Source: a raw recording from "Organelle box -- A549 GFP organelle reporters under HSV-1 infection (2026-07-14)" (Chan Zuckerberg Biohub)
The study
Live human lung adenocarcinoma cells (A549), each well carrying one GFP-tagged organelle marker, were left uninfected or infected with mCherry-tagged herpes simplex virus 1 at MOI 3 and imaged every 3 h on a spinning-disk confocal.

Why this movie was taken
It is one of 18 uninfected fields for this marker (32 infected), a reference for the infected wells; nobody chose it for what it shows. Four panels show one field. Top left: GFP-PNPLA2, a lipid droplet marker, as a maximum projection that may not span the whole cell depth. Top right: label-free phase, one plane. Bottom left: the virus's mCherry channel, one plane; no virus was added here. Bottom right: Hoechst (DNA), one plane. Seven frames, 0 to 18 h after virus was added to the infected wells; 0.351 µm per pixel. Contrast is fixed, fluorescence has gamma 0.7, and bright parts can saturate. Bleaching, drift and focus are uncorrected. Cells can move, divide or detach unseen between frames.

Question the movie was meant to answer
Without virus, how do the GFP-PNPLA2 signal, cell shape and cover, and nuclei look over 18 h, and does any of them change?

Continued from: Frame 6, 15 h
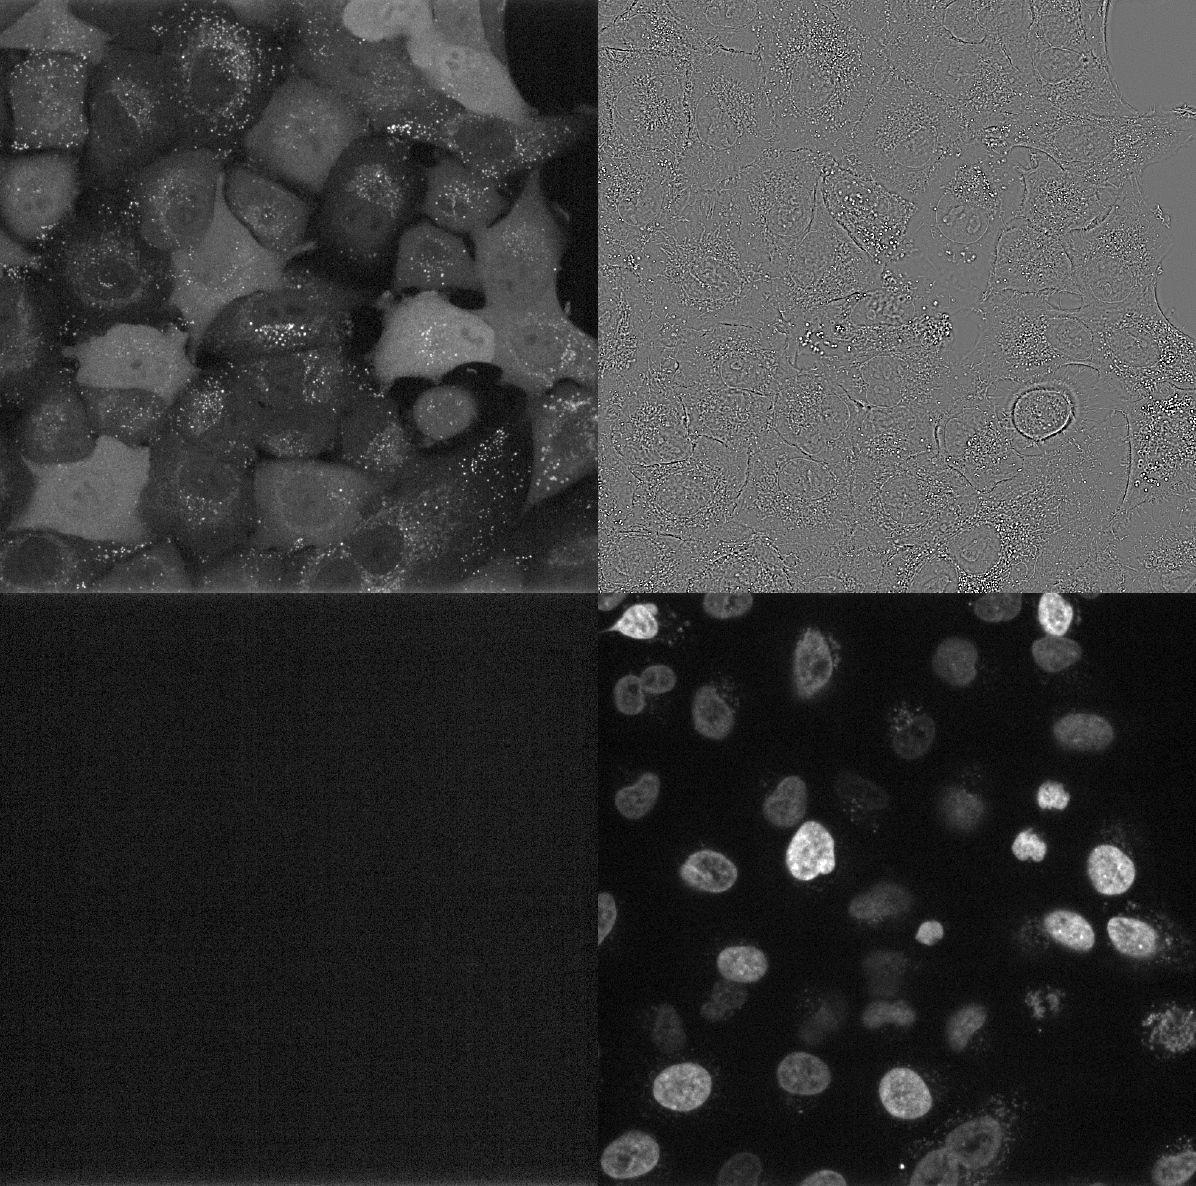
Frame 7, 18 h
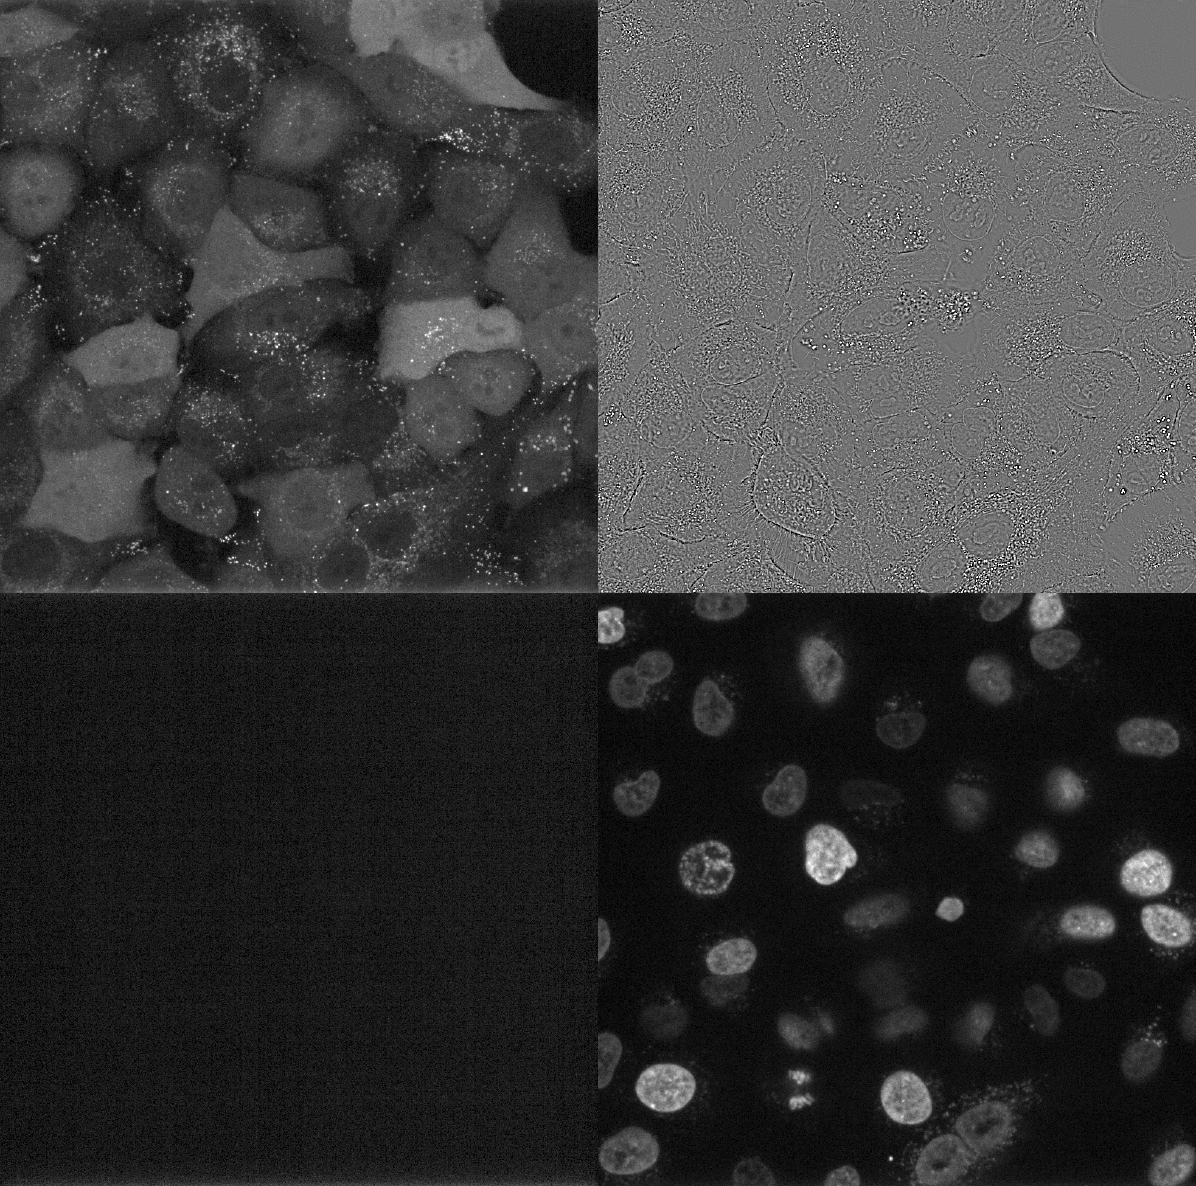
The population is still cycling at 18 h. The rounded mitotic cell on the right has given way to two adjoining flat cells with small, dim nuclei, so its rounding ended in division. Both daughters are mostly diffuse, with far fewer strong GFP-PNPLA2 puncta than the flat parent had at 12 h, so droplets were lost, shrunken, or left unlabelled or out of depth in this lineage. The two compact nuclei near the right-hand gap are larger, smoother and dimmer, as expected when chromatin decondenses in G1. The coarse nucleus in the edge cell is replaced by a smaller one, with part of another at the border, supporting prophase. A lower-left cell is in anaphase, with two parallel chromatin plates inside a contracted oval body, and a flat cell above it has condensed chromatin, probably prophase.

Spreading and division have nearly closed the sheet, to about 90% cover, leaving a gap mainly at the upper right corner. The bright cell on the right keeps the clustered puncta it already had at 12 and 15 h, so bright diffuse signal and droplet binding coexist. Across the field, puncta and diffuse signal are both weaker than at the start. The dense nucleus has shifted but stays unfragmented. mCherry stays empty: growth, rounding and droplet regrouping all occur without virus.

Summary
A549 cells store triglyceride in droplets, and PNPLA2 starts its breakdown at the droplet surface. GFP-PNPLA2 reports the lipase's location, not its activity. At 0 h the cells formed a gapped sheet, some carrying perinuclear puncta and others a bright diffuse pool. By 6 h they had spread and closed many gaps, probably still recovering from handling. Coarse puncta had loosened in one central cell but stayed clustered in its neighbour.

Proliferation then became evident: a cell was in mitosis at 9 h, another had rounded in prometaphase and two compact daughter nuclei were visible at 15 h, and a cell was in anaphase at 18 h. Probable daughters mostly kept the parent's punctate or diffuse pattern, consistent with shared droplets and inherited expression, though one lineage had far fewer strong puncta after mitosis. By 18 h division and spreading had nearly filled the field. Two poorly spread cell bodies began to recover by 9 h, the lower losing its blebs by 12 h, while one dense, probably dead nucleus persisted throughout.

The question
Without virus, cells spread and cover rises from about 63% (0 h) to 77% (6 h) and 90% (18 h). Nuclei become more numerous, roughly 30 to 44 counted, with compact, granular or fragmented chromatin at 9–18 h that fits the cell cycle. Tracked nuclei were only about 10% broader at 6 h than at 0 h; they look smaller and fainter at 3 and 12 h because the focal plane moved. Hoechst fades overall.

GFP-PNPLA2 stays mixed, punctate and diffuse, but both parts weaken: the median cell signal falls by about a third, and detectable puncta fall from about 1,430 to 910. Two other uninfected fields decline too. Once scaled to the diffuse pool, this field's puncta count is nearly constant, so dimming largely explains the loss; thinning, dilution by division, bleaching or focus could cause it. One bright cell kept its level, so uniform bleaching is not a full account. mCherry stays empty, whereas one infected field compared shows it by 9 h and its cover falls to about 37% by 15 h.

The answer is clear for cover and division, but partial for GFP: a projection that may miss depth cannot establish droplet number, enzyme amount or lipolysis.

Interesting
1. The lower blebbed cell of 0–9 h very probably divided. Its unusually faint nucleus can be followed through loss of blebs at 12 h and mitosis at 15 h to two faint daughters at 18 h. Blebbing was compatible with later cycling. Faint staining beside Hoechst-filled vesicles could reflect poor uptake or efflux, since A549 contains a minority with weak Hoechst staining sensitive to verapamil (PMC6000669). An efflux inhibitor and a caspase reporter would test both ideas.

2. Two touching nuclei share what looks like one droplet-bearing cell at upper left. They are already at the left edge at 3 h, while the separate pair of 0 h is still in view, so they are not that pair. A similar touching pair lies in the droplet-rich cell at the lower edge at 15 and 18 h. Binucleation is likely but unproven; a membrane label and z-stacks would decide.

3. Three bright diffuse cells (central, lower left, bottom centre) keep single, undivided nuclei throughout, whose outlines grow from about 200 to 265–280 square micrometres. The central one also has a lasting side lobe, but is no larger than the others, so size does not argue for polyploidy. They may be cycling slowly, arrested, or simply not yet due to divide. Calibrated DNA content, lamin staining and a FUCCI cell-cycle reporter would separate these.

